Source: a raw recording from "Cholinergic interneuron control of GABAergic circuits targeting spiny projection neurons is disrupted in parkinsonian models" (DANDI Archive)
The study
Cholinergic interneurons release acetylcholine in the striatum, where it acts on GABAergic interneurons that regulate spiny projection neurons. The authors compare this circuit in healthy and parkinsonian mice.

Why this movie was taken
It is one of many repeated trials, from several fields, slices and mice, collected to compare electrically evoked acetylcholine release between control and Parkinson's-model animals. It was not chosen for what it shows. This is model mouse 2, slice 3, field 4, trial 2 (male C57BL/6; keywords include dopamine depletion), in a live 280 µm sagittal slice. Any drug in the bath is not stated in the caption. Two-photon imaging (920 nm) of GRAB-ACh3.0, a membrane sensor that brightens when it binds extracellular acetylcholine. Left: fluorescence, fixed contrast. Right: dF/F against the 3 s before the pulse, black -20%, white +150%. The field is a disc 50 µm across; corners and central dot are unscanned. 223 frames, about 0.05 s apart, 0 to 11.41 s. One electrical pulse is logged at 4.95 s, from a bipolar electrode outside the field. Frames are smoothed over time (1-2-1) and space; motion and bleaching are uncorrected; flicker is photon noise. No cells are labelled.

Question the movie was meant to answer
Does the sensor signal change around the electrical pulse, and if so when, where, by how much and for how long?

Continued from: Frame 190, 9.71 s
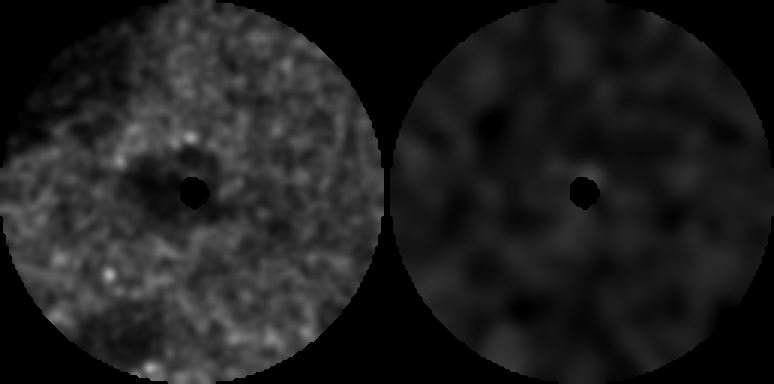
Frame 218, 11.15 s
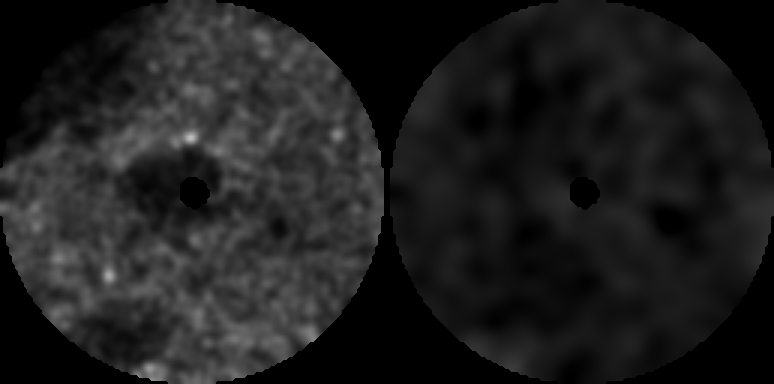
Acetylcholine signalling stays at rest from 9.71 to 11.15 s, about six seconds after the pulse: the sensor remains about 4 to 6% below its pre-pulse level, and no patch of neuropil brightens and persists. A single pulse therefore left no visible after-release from the cholinergic axons, and no local event like the one at 3.60 s has stood out since recovery. That event stays unreplicated, so it cannot mark a favoured release site.

A small spot in the neuropil dips at 11.15 s, in raw fluorescence too, and a weaker dip lay close by at 9.71 s, but not steadily in between. Noise over a sensor-poor process is likelier than local acetylcholine loss, since the surrounding tissue is not shifting.

The field-wide deficit has deepened by about another 1%. It has followed one nearly straight slide since the start of the recording, interrupted only by the evoked response, so bleaching is its likeliest cause. A small lasting drop in tonic release is not needed to explain it, although it cannot be excluded.

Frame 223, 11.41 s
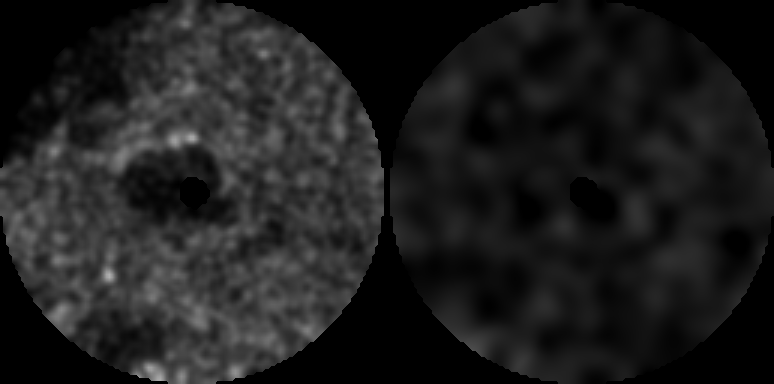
Acetylcholine signalling is still at rest when the recording ends, about 6.5 s after the pulse, with the neuropil about 6% below its pre-pulse level and no new release from the cholinergic axons. The mottling is slightly stronger in the last frame, but it has no neighbour after it to smooth with, so extra noise is expected.

The small neuropil dip seen at 11.15 s fades within about 0.15 s, favouring noise. A dip at the probable soma's edge beside the unscanned centre instead deepens from 11.26 to 11.41 s. The tissue shows no measurable shift at this point, so noise over sparse membrane is likelier than movement or a local loss of acetylcholine.

Overall, this trial shows one small spontaneous pocket of release, then one field-wide evoked release, peaking within about 0.1 s and gone within about 1.5 s. The slow decline beneath both runs through the whole recording and fits bleaching. Whether dopamine loss shaped the response requires the control trials.

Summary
Striatal cholinergic axons release acetylcholine into the neuropil, and acetylcholinesterase and diffusion remove it. GRAB-ACh3.0 on cell membranes reports that balance, with some lag. The neuropil stayed at rest until the pulse, apart from one local rise beside the likely soma at 3.60 s. The pulse, logged at 4.95 s, then raised the signal across the field; the faint rise shown at 4.88 s is borrowed by smoothing from the next scan. The interior was near its maximum within about 50 ms, and the displayed peak came near 5.04 s. Many axon branches probably released together. The outer rim lagged because of scan order. Sensor-poor structures, including the second probable cell body and the large dark edge area, responded little.

The signal was falling by 5.09 s, had halved by about 5.2 s and was close to rest at 5.81 s. The last excess faded by about 6.4 to 6.5 s. No second field-wide release followed through 11.41 s. The slice also shifted by about 0.75 µm at the pulse and relaxed over some three seconds, which explains most of the bright and dark borders. A slow slide of somewhat under 1% per second, present before the pulse and in other recordings, fits bleaching.

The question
Yes: the sensor brightens at the pulse, and this trial answers clearly that it does and roughly how. The rise spans nearly all sensor-bearing neuropil, averaging about 100% above baseline at 5.04 s, with 80-110% in most of the interior and 100-120% toward the rim. It halves by about 5.2 s and is gone roughly 1.5 s after the pulse, with a time constant of 0.25 to 0.32 s.

Key frames are 4.83 (rest), 4.93, 4.99, 5.04, 5.24, 5.81 and 6.84 s. Latency within the scan is unresolved. The value above 150% beside the probable soma is inflated by movement. Another field from this mouse peaked near 54%, and two control fields near 82% and 10%, so fields vary widely and one trial cannot show an effect of dopamine loss.

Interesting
1. A patch about 14 by 9 µm brightened by about 35% at 3.60 s, before any pulse, lengthened to about 18 µm and faded by about 4.1 s. It could be spontaneous release from a few axon branches. Confidence is fairly high that the signal is real and moderate in its source, from one event. Long unstimulated recordings, with and without tetrodotoxin or a muscarinic antagonist that blocks the sensor, would test whether such events recur and need spikes.

2. The neuropil strip along one side of the probable soma exceeded its surroundings. Most of this excess disappears when the 0.75 µm shift is undone; what remains at the peak lies over a dim baseline. Confidence that dense cholinergic terminals contribute is very low. Motion-corrected repeats, then staining for the vesicular acetylcholine transporter, would test it.

3. Strongly and weakly responding parts of the interior decayed by similar fractions, with a time constant near 0.25 s, and the rim slightly more slowly, near 0.32 s. This could mean unsaturated acetylcholinesterase, or partly sensor unbinding. An acetylcholinesterase inhibitor prolongs this sensor's single-pulse response in other striatal slices (PMC13449880), which favours a part for the enzyme. Confidence is moderate. Graded inhibition and varied pulse strength in this preparation would separate the two.

